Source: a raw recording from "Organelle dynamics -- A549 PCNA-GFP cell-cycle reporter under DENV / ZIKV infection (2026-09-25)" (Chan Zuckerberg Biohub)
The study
Live A549 human lung adenocarcinoma cells, endogenously tagged with PCNA-GFP, are left uninfected or infected with dengue or Zika virus (MOI 5) and imaged in 3D on a combined label-free and light-sheet microscope. Each condition has one well of 33 fields; 70,000 cells were seeded per well.

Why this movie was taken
It is one field of the Zika well (C4) in a systematic collection and was not chosen for what it shows, so it may be uneventful. Left panel: fluorescence, white = PCNA, a cell-cycle reporter that marks DNA replication foci in S phase. Right panel: label-free phase of the same field, one plane. No channel reports which cells are infected. There are 91 frames, 30 min apart, from 3 h to 48 h after infection; 0.227 µm per pixel. Fluorescence is a projection that may not span the cells' whole depth, reduced in size and shown at gamma 0.55 with fixed contrast; the brightest parts can saturate. Bleaching, drift and focus were not corrected. Fields of one well can overlap, so they are not independent replicates.

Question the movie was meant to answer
How do the PCNA signal, cell-cycle behaviour and cell appearance behave over time in a Zika-infected culture, and does this differ from uninfected or dengue-infected wells?

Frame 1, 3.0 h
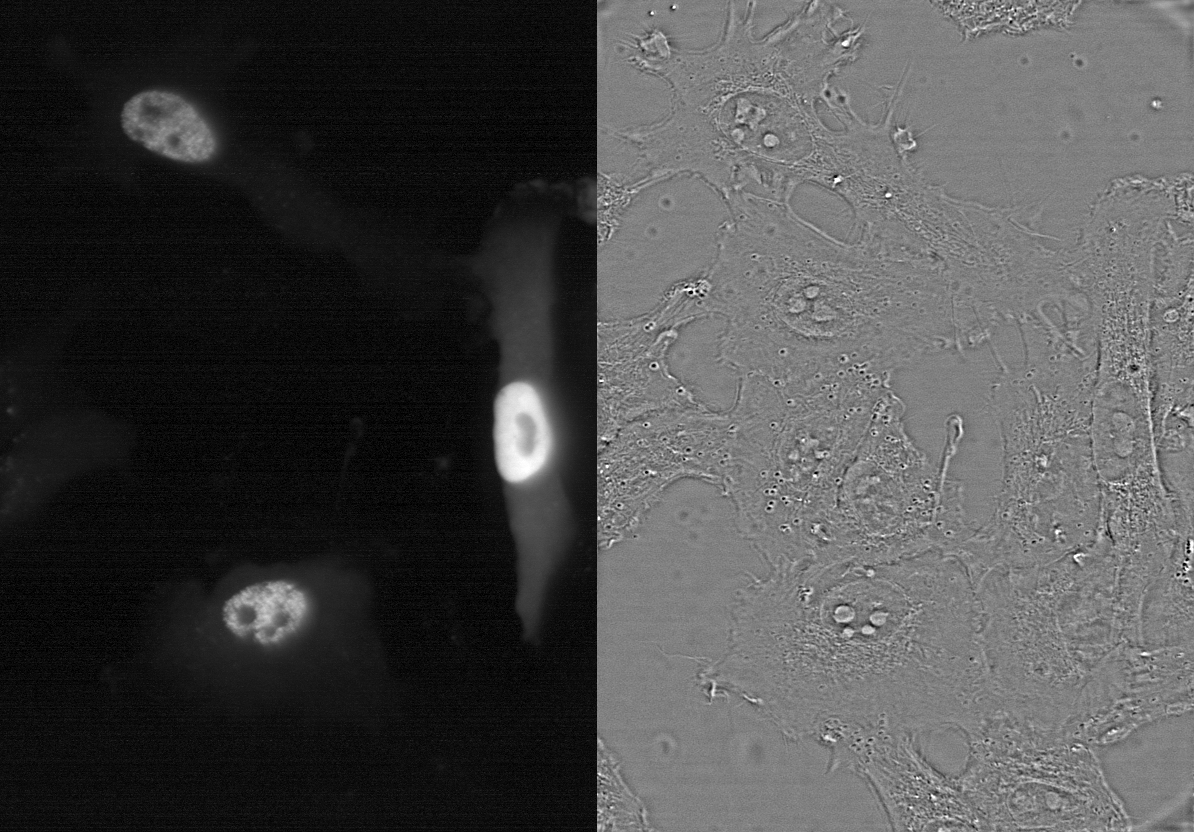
PCNA is the ring-shaped clamp that holds DNA polymerase on its template. In G1 and G2 it is spread through the nucleoplasm, and in S phase much of it gathers at replication sites, first as many fine foci and later as fewer, larger ones. The tag therefore reports where each A549 cell is in its cycle. Zika replicates its RNA in the cytoplasm on remodelled ER, so any effect on PCNA would be indirect, through stress, checkpoint or death pathways. At 3 h the virus has probably only entered and begun translation, and nothing here shows which cells are infected.

The cells look healthy: they are flat, adherent and in loose contact, with ruffles and thin protrusions at free edges and prominent nucleoli. Only three nuclei fully in view carry strong PCNA-GFP, although phase shows several more cells, so the others probably lack the tag or express little. The upper and lower labelled nuclei have granular PCNA that spares the nucleoli, coarser in the lower one, which suggests both are in S phase. The elongated cell has much more PCNA, smooth around its nucleolus and also present in the cytoplasm. This fits a gap phase, perhaps G2, though near-saturation could hide foci.

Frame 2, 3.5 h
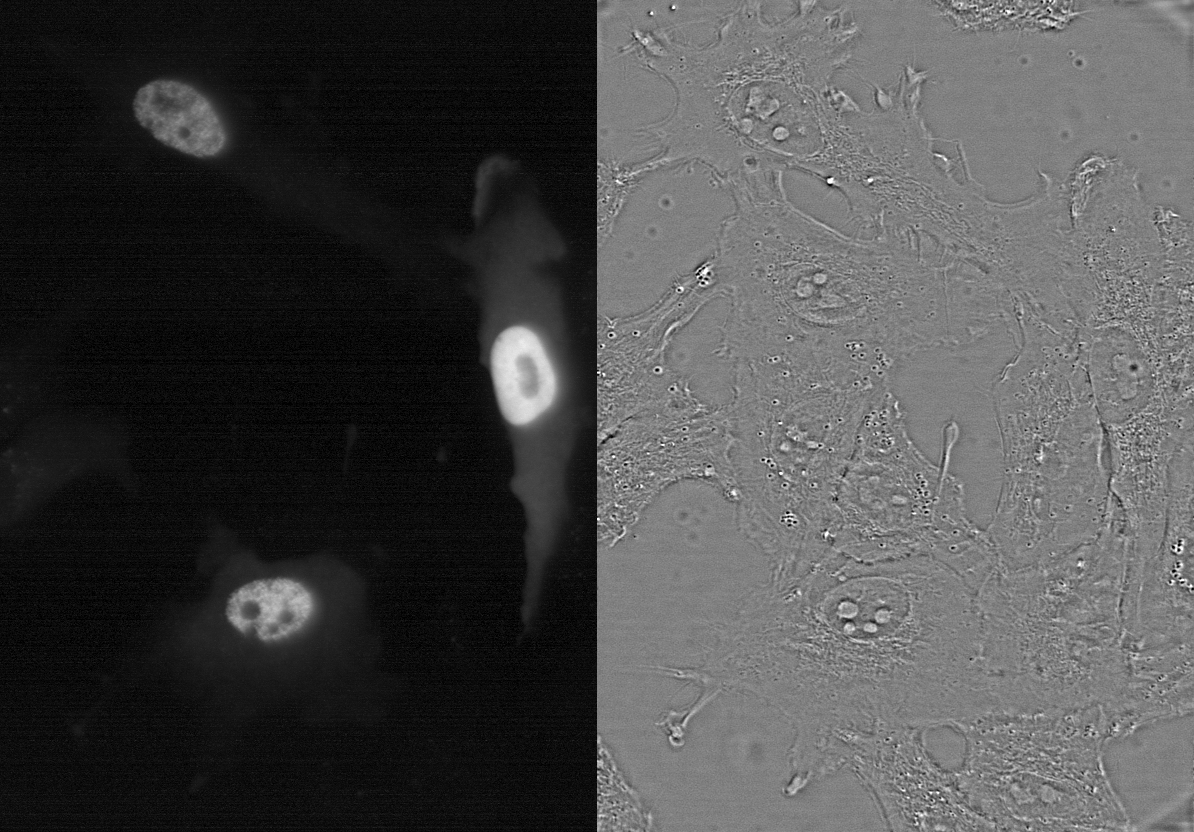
The elongated cell is migrating. Its front has advanced with a ruffled, curled lamella, and its nucleus has moved forward by a little over half its own length. The tail tip has barely moved and the tail has thinned, so the rear is probably still held by adhesions while actin-driven protrusion and actomyosin contraction bring the cell body forward. Free PCNA in the cytoplasm outlines the ruffle, where the extra brightness probably reflects thicker, folded cytoplasm rather than recruitment of PCNA. Its nuclear PCNA remains smooth around the nucleolus, still fitting a gap phase, so this cell is moving without any sign of starting replication or mitosis.

The other two labelled nuclei keep their granular PCNA, consistent with S phase continuing, which in human cells takes several hours. The lower one looks slightly less coarse, but one interval cannot separate focus turnover from a change of focal plane. Neighbours remodel their edges and stay spread, with no visible damage attributable to Zika.

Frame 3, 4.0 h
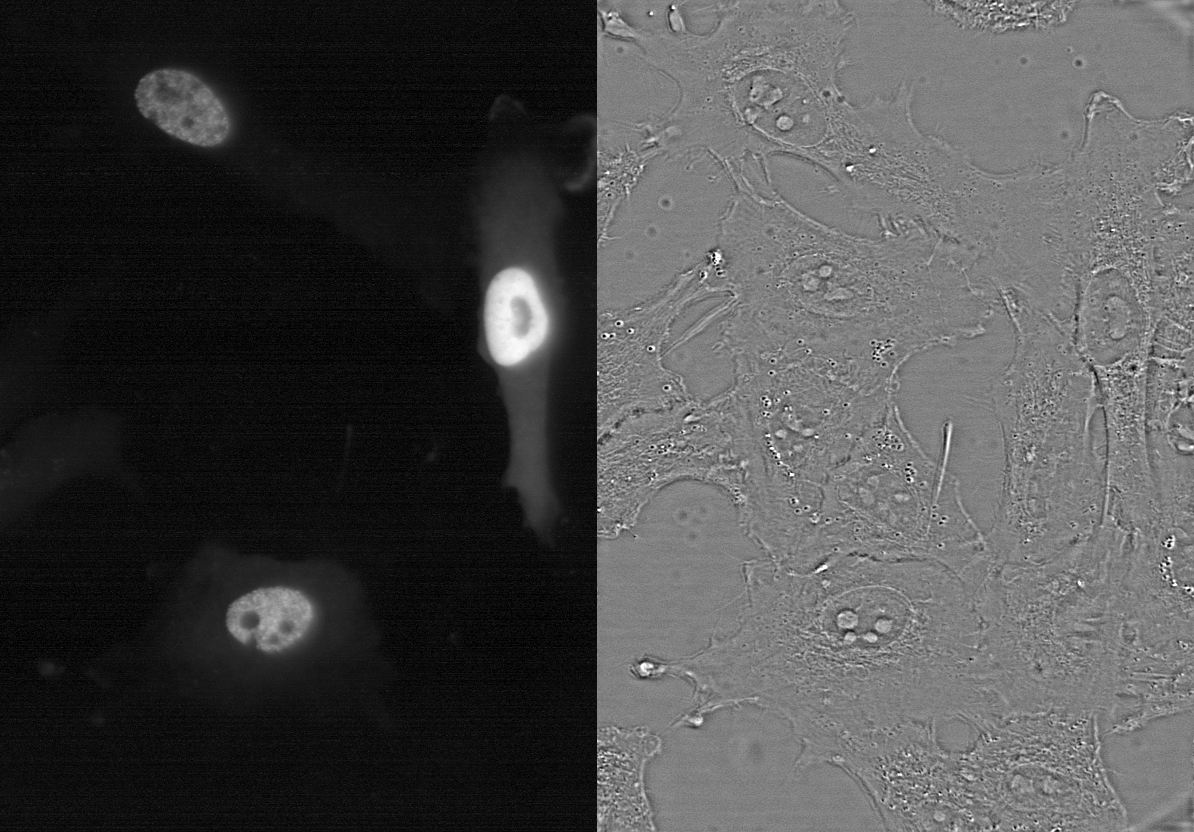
The elongated cell has now released its rear, completing the step the previous frame set up. The thin tail has pulled in by about one nuclear length and ends in a short, ragged stump. The front has advanced again, and the nucleus has moved forward by more than half its length. This supports the earlier guess that adhesions were holding the tail. Probably those adhesions gave way and actomyosin tension drew the rear in, although 30 min sampling cannot show whether it snapped or slid. The curled part of the front has flattened, as expected of a transient ruffle. Its nuclear PCNA stays smooth, so migration continues without visible replication foci.

The lower S-phase candidate looks finer-grained for a second interval, and the upper one also seems less contrasted. Foci may be dispersing, but a focus shift could do the same, so their S-phase assignment remains provisional. Neighbouring cells remodel their edges but remain spread, with no rounding or blebbing.

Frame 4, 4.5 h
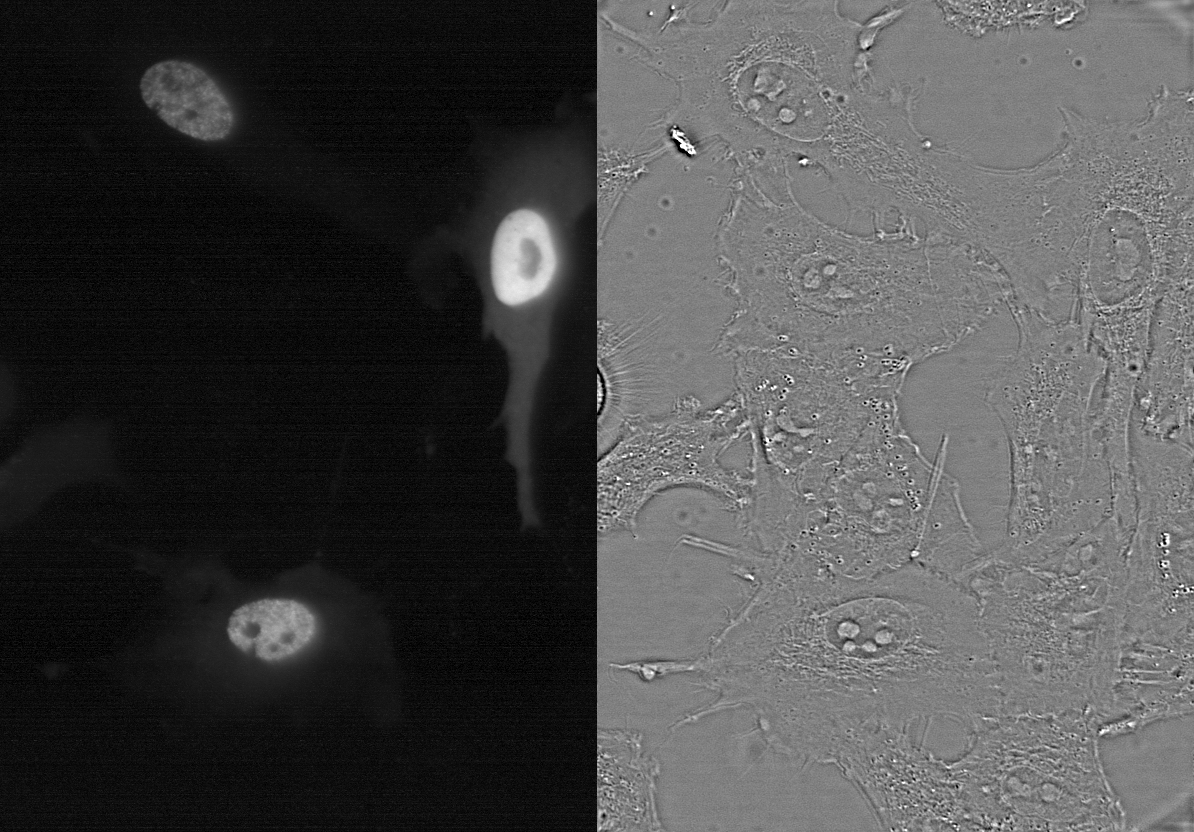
A cell at the left margin has rounded up. At 4.0 h it was spread with a pointed process. Now that ground is bare, and fine fibres radiate from a curved, highly refractile edge just entering view. These are probably retraction fibres, left where a rounding cell stays tethered to its old adhesions. Mitotic entry is the likeliest cause, but most of the cell is out of view, so detachment or early death remains possible; one rounding cell says nothing specific about Zika.

The elongated cell has begun another stretch. Its nucleus advanced by over half its length and its front fanned out, while the tail tip hardly moved and the tail thinned. New adhesions probably hold the rear again, so front and rear advance out of step. Nuclear PCNA remains smooth.

The lower nucleus keeps its fairly coarse PCNA texture and has lost no more contrast since 4.0 h, so the suggested dispersal of foci has not continued. The earlier drop could have been a focus shift. S phase remains plausible for it, though a coarse texture alone does not prove replication.

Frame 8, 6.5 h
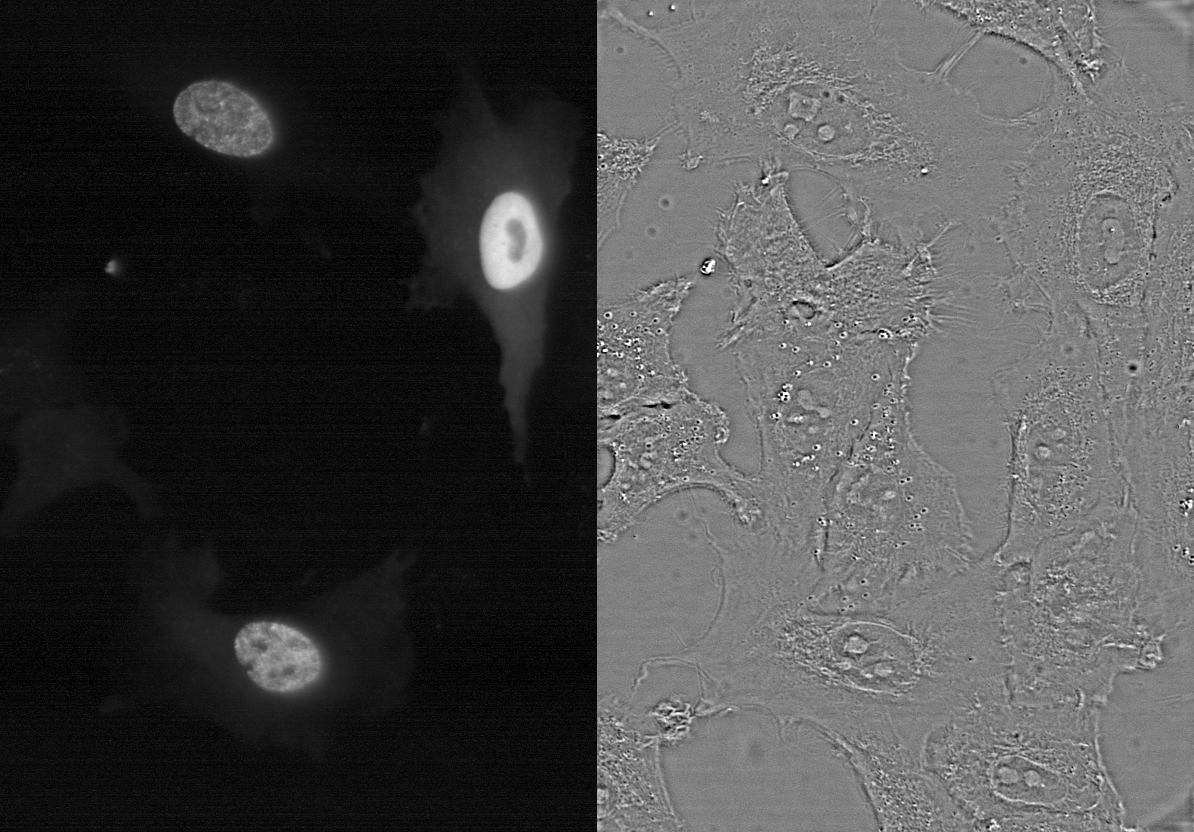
An unlabelled-looking cell just below the upper S-phase candidate went through mitosis. At 5.5 h it was flat, with visible nucleoli. By 6.0 h it had rounded, retraction fibres splayed from its edges, and a bar of material crossed its middle, probably the metaphase plate. By 6.5 h it has become two lobes split by a deep cleft and already respreading, as expected after anaphase and furrowing, though abscission is not resolved. Anaphase onset on this timescale argues against a prolonged spindle checkpoint arrest in this cell, whose infection status is unknown. At the left margin, two apposed, spread cells now occupy the site of the earlier rounding; this supports mitosis there, but cropping leaves their parentage uncertain.

The elongated cell advanced until about 5.0 h, then stalled. Its tail shortened while its front widened sideways, suggesting weakened polarity. Its nuclear PCNA remains smooth.

The upper nucleus now has clearer granules, some at its rim, perhaps mid-S phase; the lower remains coarse.

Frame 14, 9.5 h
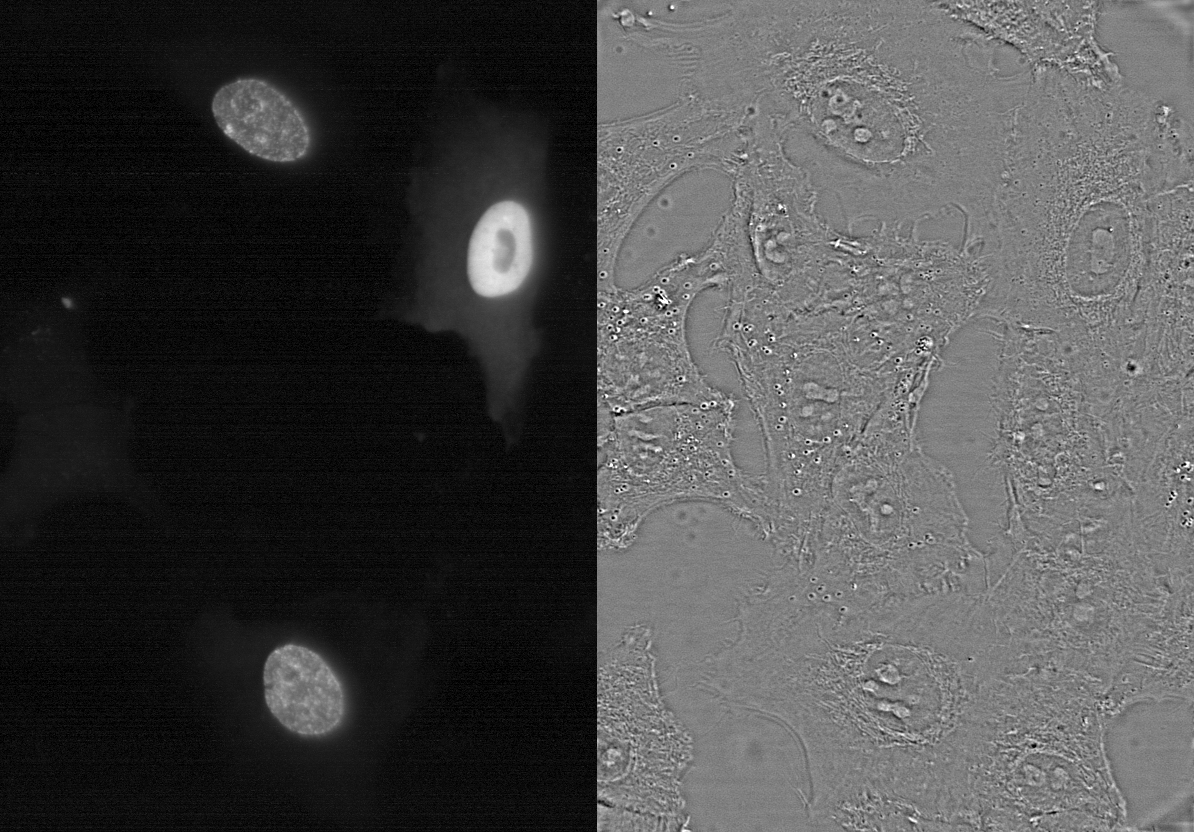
The mitosis seen at 6.5 h has produced two viable-looking daughters. By about 7.5 to 8.0 h each has a distinct nucleus with nucleoli, so nuclear envelopes and nucleolar transcription have probably been rebuilt. Both cells then flatten, and the left one elongates beside the gap. Whether either is infected remains unknown, but this division was completed without visible failure.

The lower nucleus changes gradually: its coarse PCNA pattern, with dark nucleolar gaps, becomes finer and more even, with small bright puncta, while the nucleus enlarges slightly. The gaps fade although phase still shows nucleoli, so focus or flattening may contribute. Progress through S phase is plausible, though the early coarse texture could instead have been PCNA excluded from dense chromatin before S. The upper nucleus keeps rim signal and gains a few brighter foci, which fits mid to later S.

The elongated cell remains stalled, its tail shortened and body broad. Smooth nuclear PCNA for 6.5 h argues for a prolonged gap phase. No visible cytopathic change has appeared.

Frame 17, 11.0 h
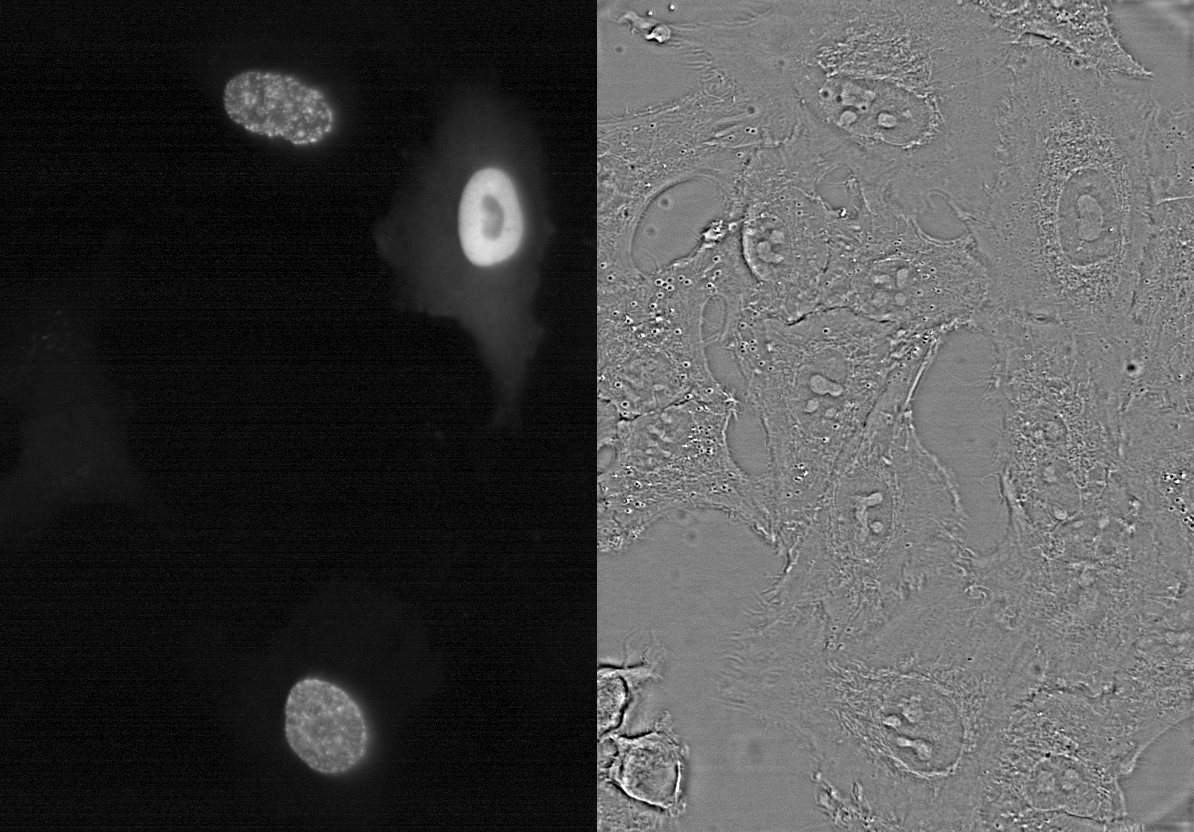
The upper labelled cell now looks firmly in mid-to-late S phase. Its PCNA has gathered step by step from a granular texture into discrete bright foci inside the nucleus and along its rim, with darker nucleoplasm between them. This fits clamps loading at clustered replication sites, including later-replicating chromatin at the nuclear envelope and around nucleoli. The opposite change in the lower nucleus, which keeps fine grain and small puncta, argues against a shared focus shift; its stage remains uncertain.

The unlabelled-looking cell at the lower left probably divided. It was flat at 10.0 h, compacted by 10.5 h, and is now two rounded, refractile bodies with retraction fibres; metaphase was not captured. A cell at the top margin rounded at 10.0 h and was spreading again by 10.5 h, perhaps also mitosis, though cropping hides the outcome.

The elongated cell creeps forward by roughly a third of a nuclear length, extending a side lamella. Its PCNA stays smooth, so proliferation continues around a persistent gap-phase cell, with no clear cytopathic effect.

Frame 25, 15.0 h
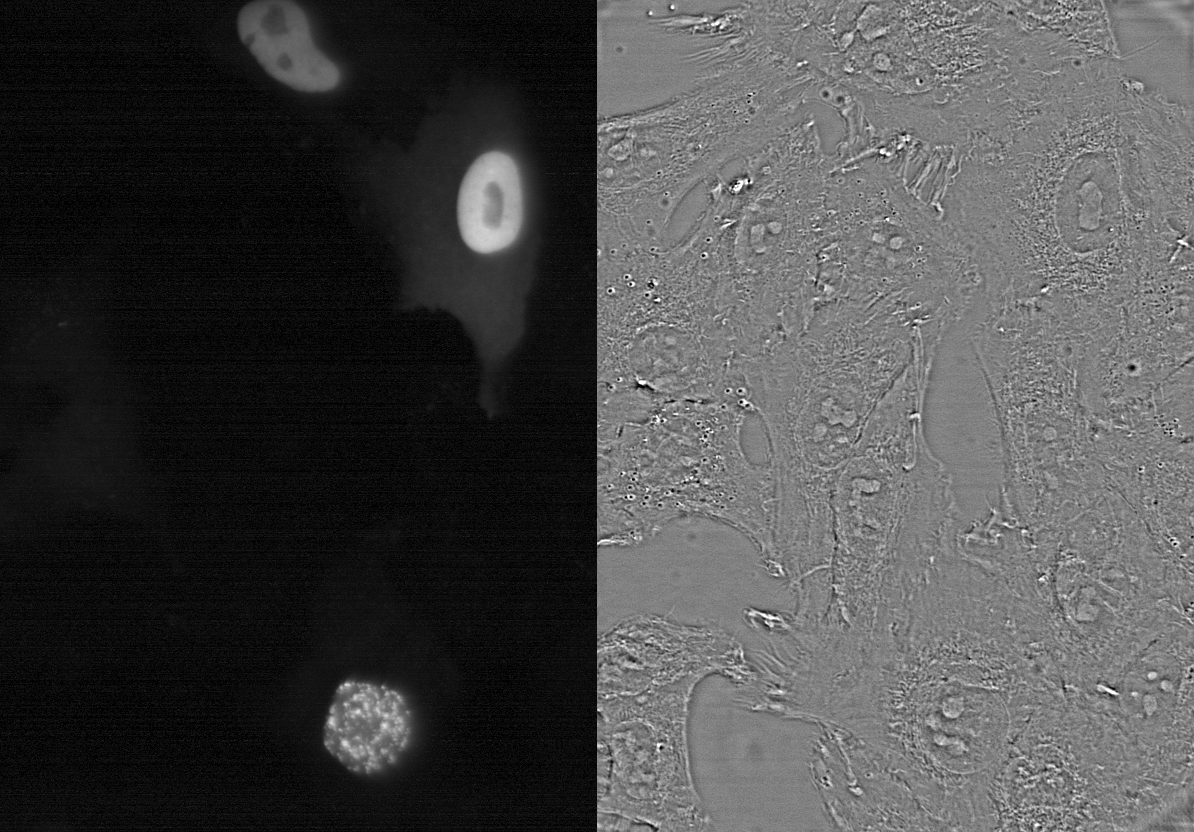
The upper labelled cell has finished S phase and probably entered G2. Its PCNA foci thinned to a few bright spots by 13.0 to 13.5 h and were gone by 14.0 h, leaving smooth nucleoplasm with sharply excluded nucleoli. As the last forks finish, clamps are normally unloaded (in human cells largely by the ATAD5 complex) and rejoin the diffuse pool. A focus shift is unlikely, since the lower nucleus sharpened over the same hours.

That lower cell moved the other way. Its fine grain condensed steadily from 12.5 h into many discrete bright foci, some at the rim, fitting mid-to-late S. Fine-grained early S probably preceded this, so its coarse PCNA at 3 h was more likely a pre-S texture than replication foci.

The elongated cell stays smooth at 12 h, long for an ordinary G2, so G1 or arrest now seems likelier. The lower-left refractile pair flattened by 11.5 h, supporting completed division. Replication proceeds in this field without obvious cytopathic damage.

